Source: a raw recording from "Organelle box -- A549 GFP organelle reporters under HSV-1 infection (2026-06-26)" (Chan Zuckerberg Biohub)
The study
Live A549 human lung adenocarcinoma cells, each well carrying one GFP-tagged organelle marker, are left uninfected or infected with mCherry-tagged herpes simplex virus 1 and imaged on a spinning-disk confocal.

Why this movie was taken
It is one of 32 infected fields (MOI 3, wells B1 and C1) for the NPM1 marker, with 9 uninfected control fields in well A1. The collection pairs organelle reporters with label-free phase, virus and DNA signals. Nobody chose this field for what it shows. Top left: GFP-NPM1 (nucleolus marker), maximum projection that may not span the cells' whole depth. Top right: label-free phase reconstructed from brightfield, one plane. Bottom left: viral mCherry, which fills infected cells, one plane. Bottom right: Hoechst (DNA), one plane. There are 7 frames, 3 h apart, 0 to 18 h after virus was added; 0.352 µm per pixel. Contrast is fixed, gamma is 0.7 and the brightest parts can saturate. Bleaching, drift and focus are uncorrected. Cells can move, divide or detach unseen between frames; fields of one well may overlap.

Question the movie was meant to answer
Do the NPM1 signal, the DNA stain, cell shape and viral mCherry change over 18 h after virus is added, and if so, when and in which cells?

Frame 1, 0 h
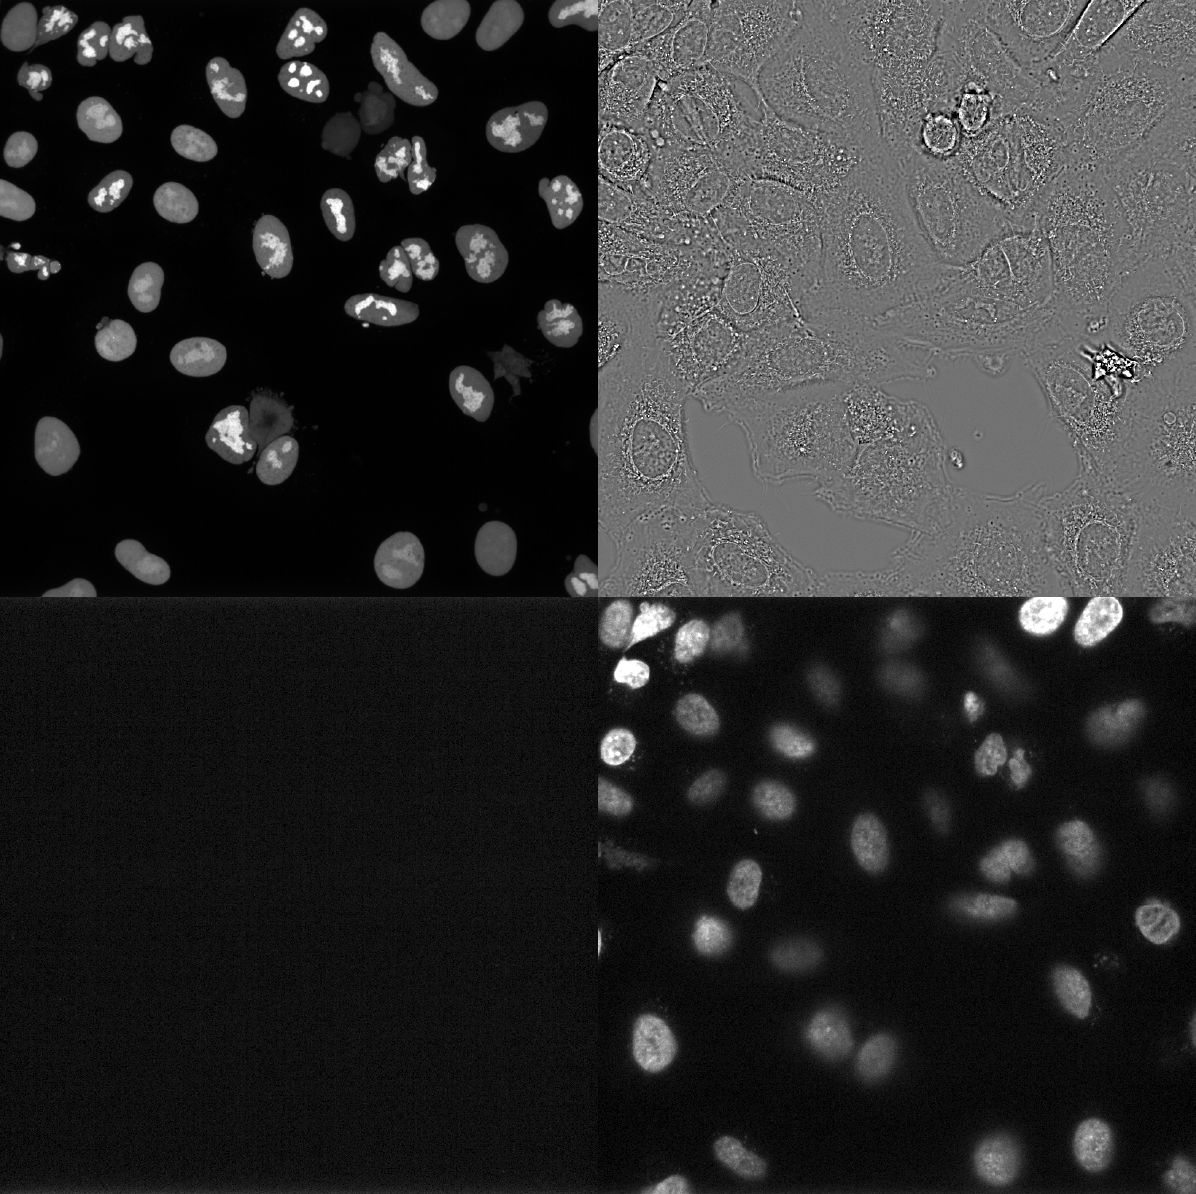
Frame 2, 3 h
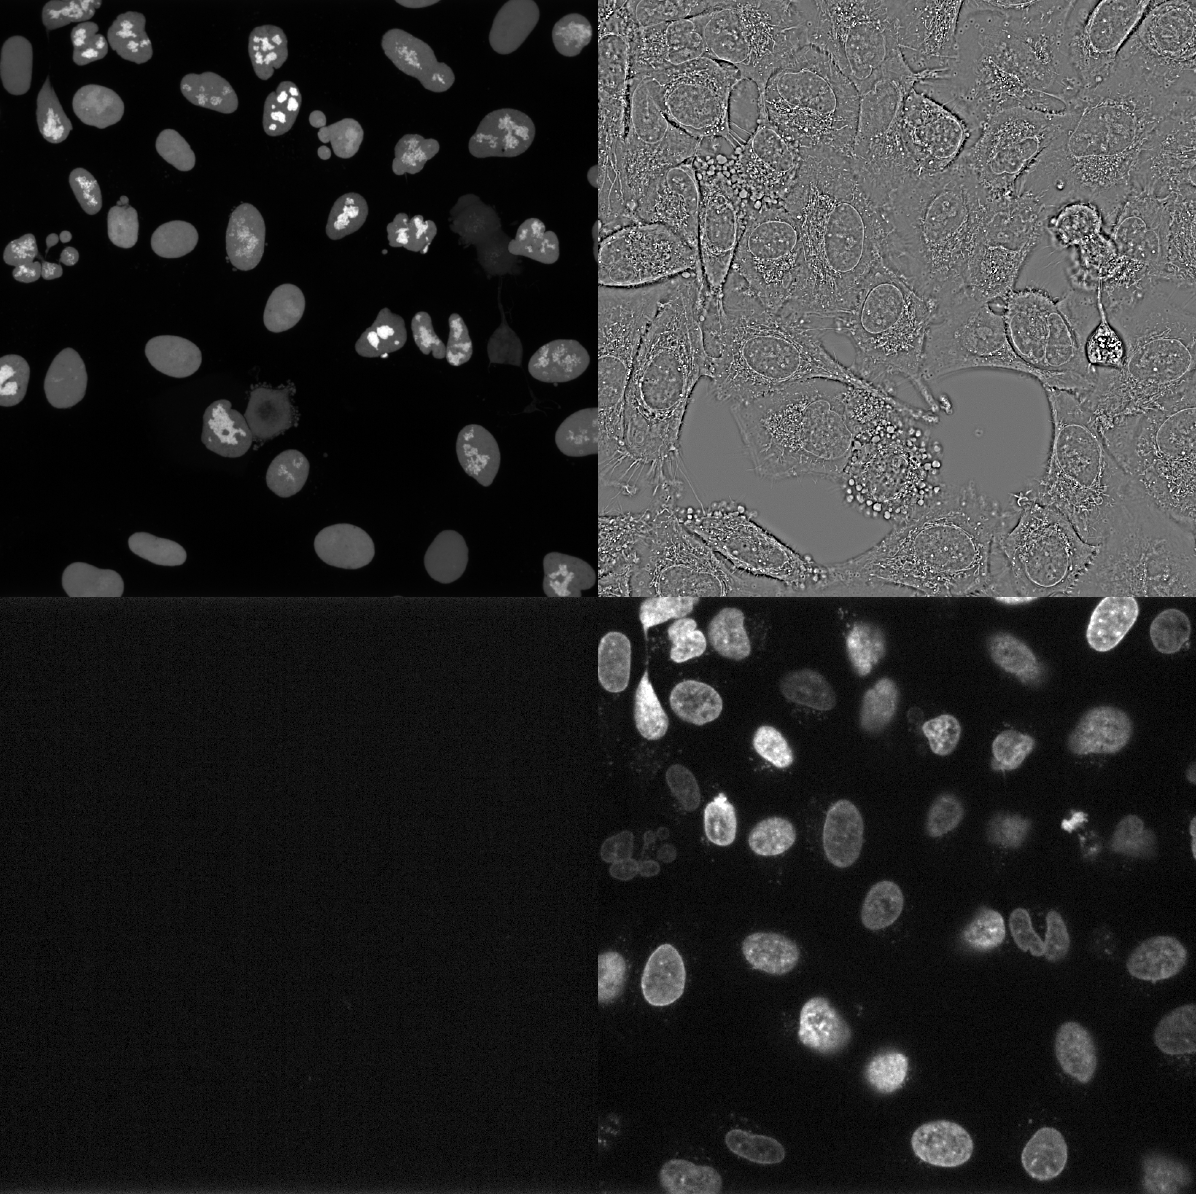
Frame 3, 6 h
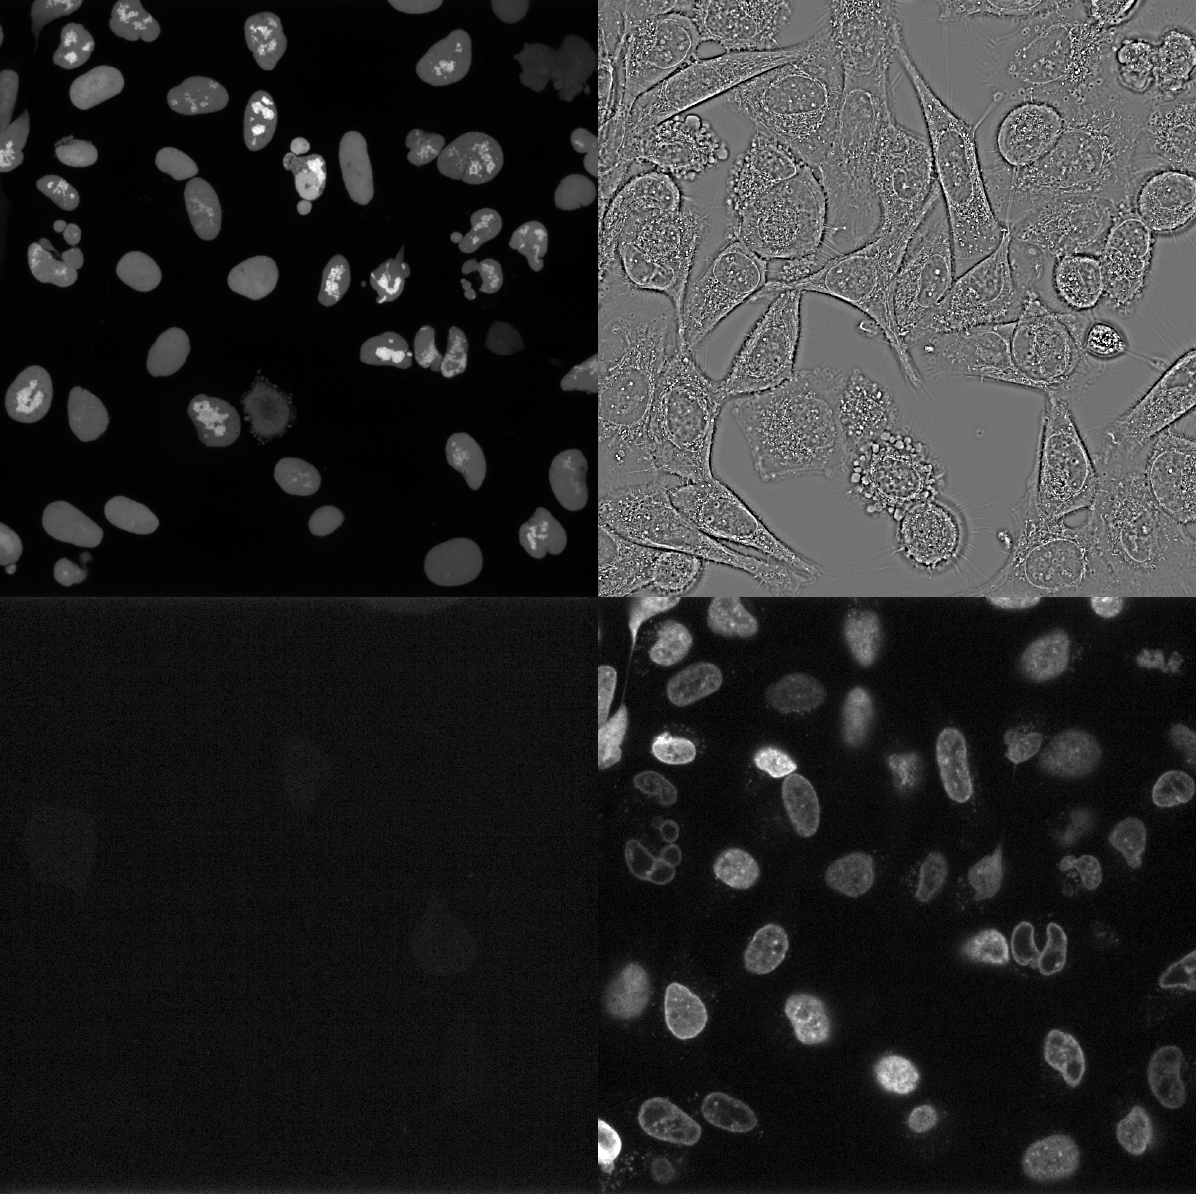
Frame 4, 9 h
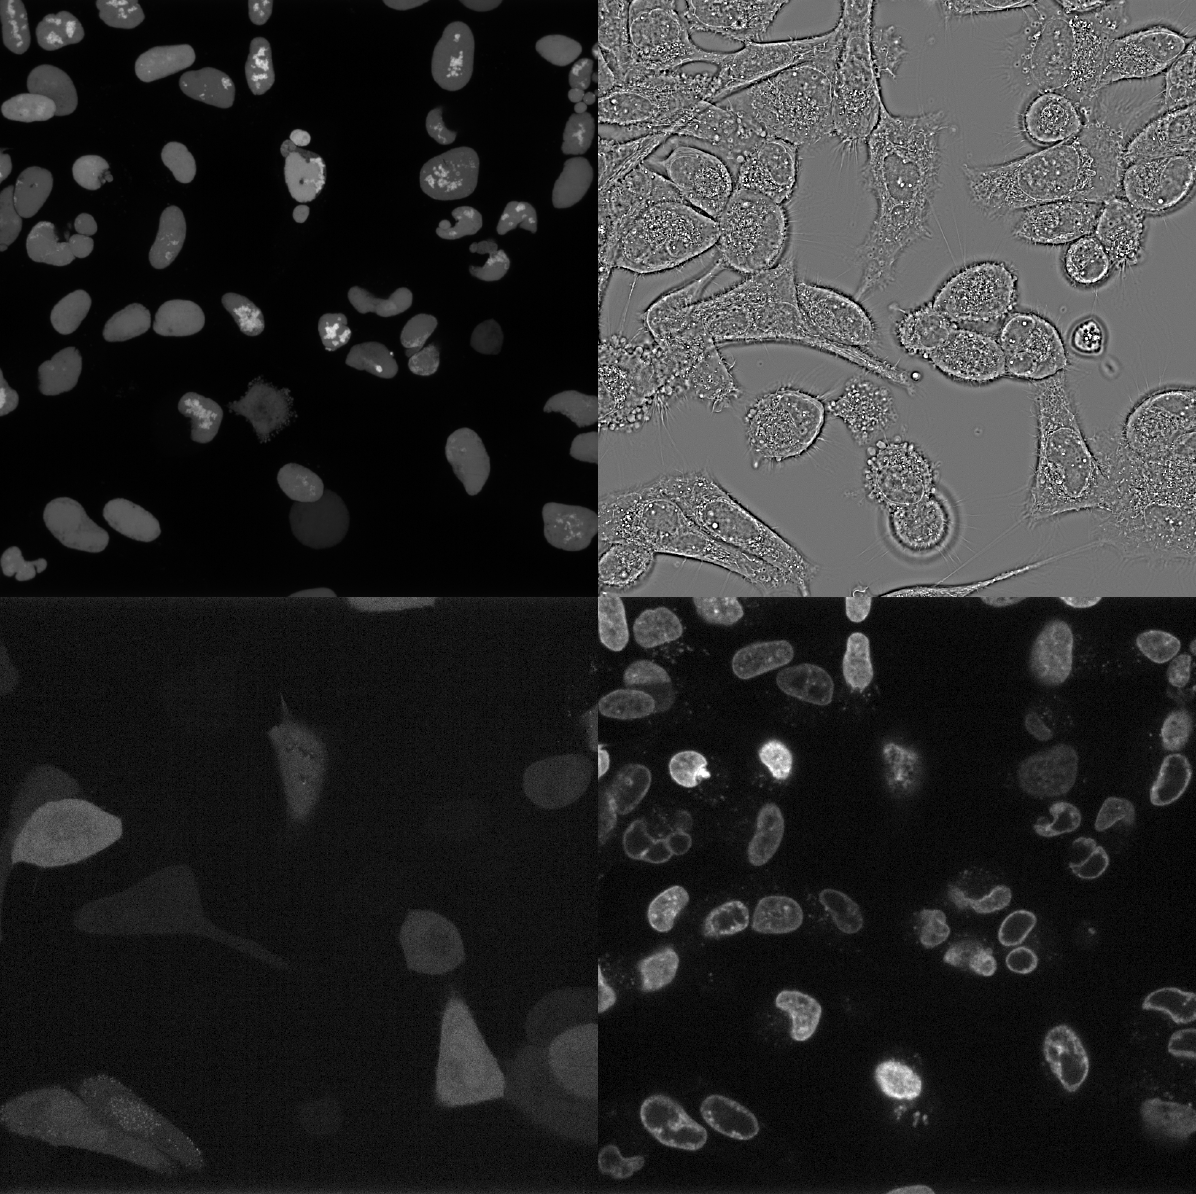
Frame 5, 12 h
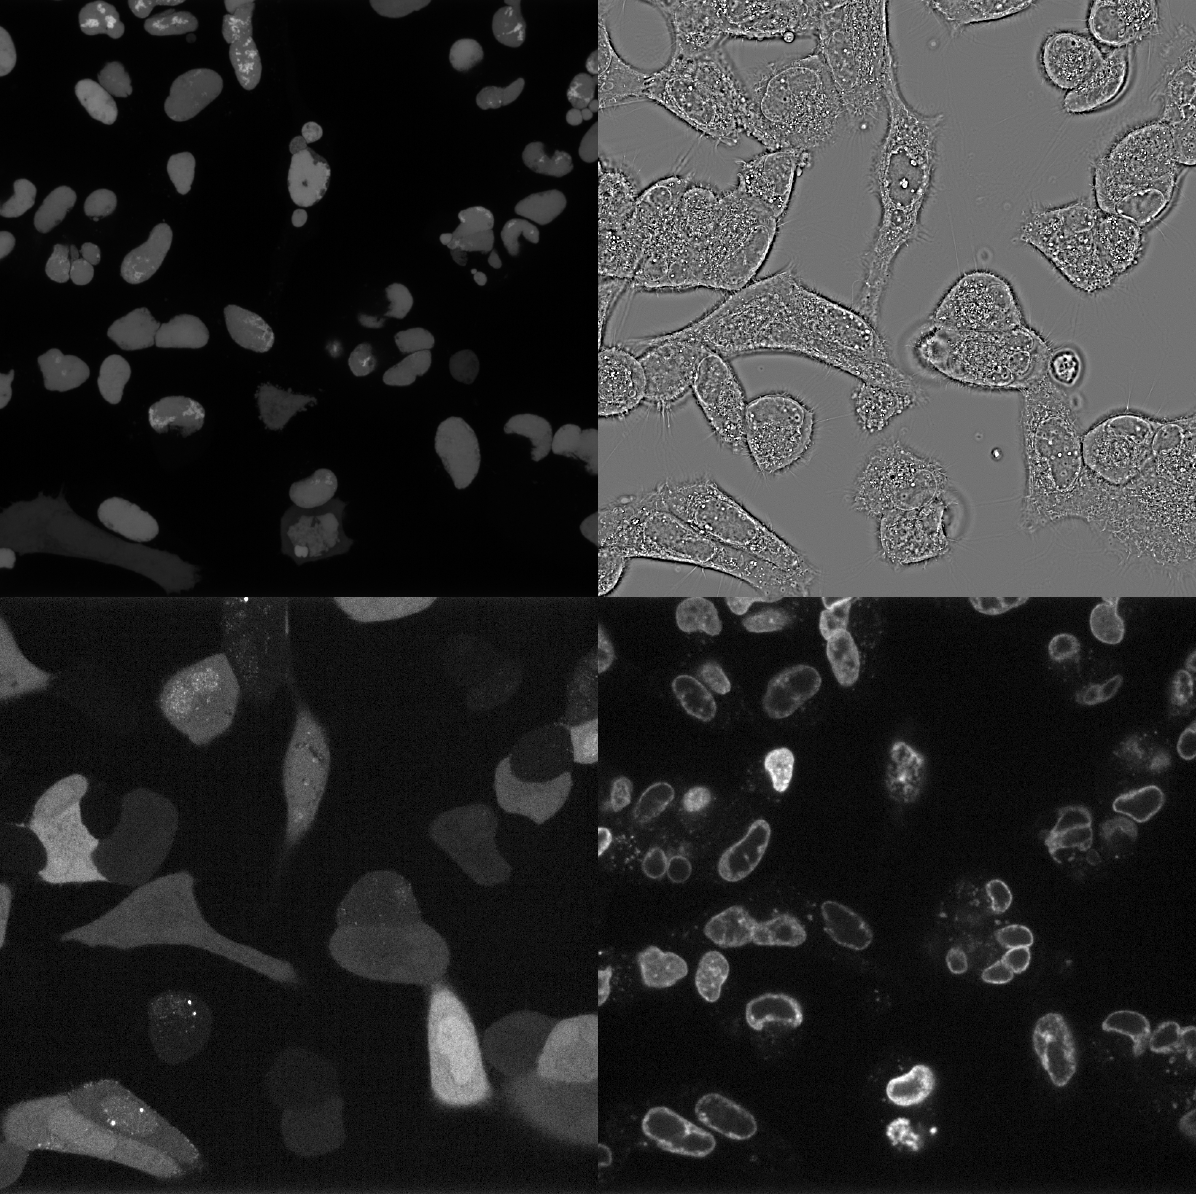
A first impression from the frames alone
A cell goes through nucleolar loss, chromatin margination and NPM1 escape without detectable mCherry. Seen: this cell has a hollow, rimmed nucleus and NPM1 in its cytoplasm at 18 h, yet its mCherry stays at background in every frame. Inference: it is either infected by virus that does not express the reporter (reporter loss, silencing, or an infection with early but little late expression), or undergoing a non-viral death that mimics infection. If the first, mCherry misses part of the infected population, and mCherry-negative cells are not clean bystanders.

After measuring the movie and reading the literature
An infected-looking cell that never lights up
One cell in a herpes-infected culture passes through nuclear changes like those of its glowing infected neighbours, yet the virus's red marker stays undetectable in it at every time it can be followed (9 to 18 h), so the marker may have missed one infected cell.

The deciding test, staining this cell for viral antigen or genome, cannot be run on these images. What is seen is a mismatch between one cell's nucleus and its marker; that virus caused it is inferred, and why the marker is dark is untested.

Herpes simplex virus builds replication compartments as host DNA moves to the nuclear rim, and redistributes NPM1. Here viral mCherry is meant to fill infected cells. One cell against an elongated mCherry-positive cell can be followed securely from 9 to 18 h. Its DNA ring is hollow at all four times (rim/core 2.7 to 3.2). NPM1 nucleoli are bright at 9 h, patchy at 12 h and almost gone at 15 h; at 18 h GFP fills the cell body, area rising from 229 to 429 µm² while summed GFP changes about 10%. Its mCherry equals empty medium at all four times (18 h: 5.75 against 5.73±0.27), while the neighbour climbs to 53.

At 18 h it is 1 of 45 segmented hollow nuclei in four infected fields with no mCherry; the other 44 run from 2.7 units above background to a median of 46. None of 60 control nuclei is hollow, although many are out of focus, weakening that control. Hollowing normally precedes mCherry by up to one frame: 7 of 7 linked cases had risen by 12 h, with 2 not linked.

Several measurements go against viral infection. NPM1 spread through the cell is not specific to virus: 3 mCherry-negative bodies in one uninfected field show it. They lack a clear Hoechst nucleus and are spread from the start, unlike this cell, but they show that NPM1 escape adds little by itself. Two B_1_3 nuclei lose nucleoli with little or no mCherry, without hollowing, and one cell there is barely positive at 18 h, so weak expression may be a continuum. The rim index also misfired on two control nuclei at earlier times.

Could processing have made it? GFP is a projection, mCherry one slice, so a cell lying above the plane would look dark. The in-focus Hoechst ring at four times argues against this, though a shared plane is undocumented. Saturation and bleaching do not explain zero signal beside a bright neighbour.

Infection without detectable reporter is the best reading (about 73%), non-viral death the main rival (about 18%). Non-fluorescent revertants of fluorescent HSV are already described (PMC5977239), and reporter false negatives are known for KSHV. What remains new is one live sequence in one cell. It does not establish how often the marker misses infected cells. Staining for ICP8 and VP5 with genome FISH would decide.

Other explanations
1. Non-viral death or stress imitating infection, about 18%. For: reporter negative; mCherry-negative bodies with spread GFP exist in a control (3 objects, A_1_3) and in infected fields (2 besides this cell). Against: the control bodies show almost no Hoechst nucleus and are already spread at the earliest times seen, whereas this cell keeps a clear nuclear ring for 9 h and spreads last.
2. Unusually long lag, about 5%. Hollowing precedes mCherry: of 9 hollow, mCherry-low nuclei flagged at 9 h, 7 could be linked to 12 h and all 7 had risen (excess 4.4 to 59); 2 were not linked. This cell stays dark for at least 9 h. Against my reading: B_1_3 (61,216), rim-flagged at 12 h, is only about 1.8 above background at 18 h, so very slow or weak cells exist.
3. mCherry outside the imaged plane, about 3%. Hoechst, also one slice, shows a crisp ring at all four times; a shared z is not documented.
4. NPM1 from the overlapping neighbour, about 1%. The GFP outline matches the mCherry-dark cell in phase; the neighbour keeps its own two GFP+ nuclei.
5. Reporter leaked out, under 1%: none seen at 9-15 h while NPM1 was still nuclear.

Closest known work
Nearest: PMC5977239 (passages opened): some fluorescent HSV constructs reverted to non-fluorescent virus through mutants arising in culture. Same: HSV reporter loss. Different: stated in the introduction for earlier VP26-fusion-type constructs, not a live cell. Left as new: only a live sequence in one reporter-dark cell.
PMC4234296 (passages opened): silencing makes a KSHV GFP reporter give false negatives. Different virus, latent infection.
PMC10901367 (passages opened): HSV-1 reporter-negative neurons may be infected with gene expression suppressed, or never reached. No independent nuclear readout.
PMC6570482 (passages opened): ICP4-negative cells are abortive; those have low viral expression.
PMC5138200 (passages opened): tracks how many HSV-1 genomes initiate expression per cell with fluorescent recombinants.
PMC6832731 (passages opened): marginalisation accompanies replication compartment growth.
PMC10535440 (passages opened) and PMC3019417 (abstract only): HSV-1 UL24 redistributes B23/NPM1.

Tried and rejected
First 18 h footprint gave mCherry 9.15 because it included the neighbour; replaced by a central disc. A loose background cut-off flagged a second main-field nucleus (164,184); it has excess 2.7 and was dropped. Two control nuclei were rim-flagged, at 9 and 12 h; inspected, both are filled, textured nuclei, so the automated index has false positives. Two other 12 h flags also fail: B_1_15 (104,92) becomes bright; C_1_3 (73,556) is a filled nucleus with nucleoli and was not followed. B_1_3 (73,174) and (67,230) are mCherry-low without nucleoli but blebbed and not hollow: partial matches that could be death or slow infection. The lognormal tail (z = -4.2) is an untested extrapolation and is not used as evidence. Hollow counts cover only nuclei passing size, shape and edge filters; many crowded or lobed nuclei were left out.

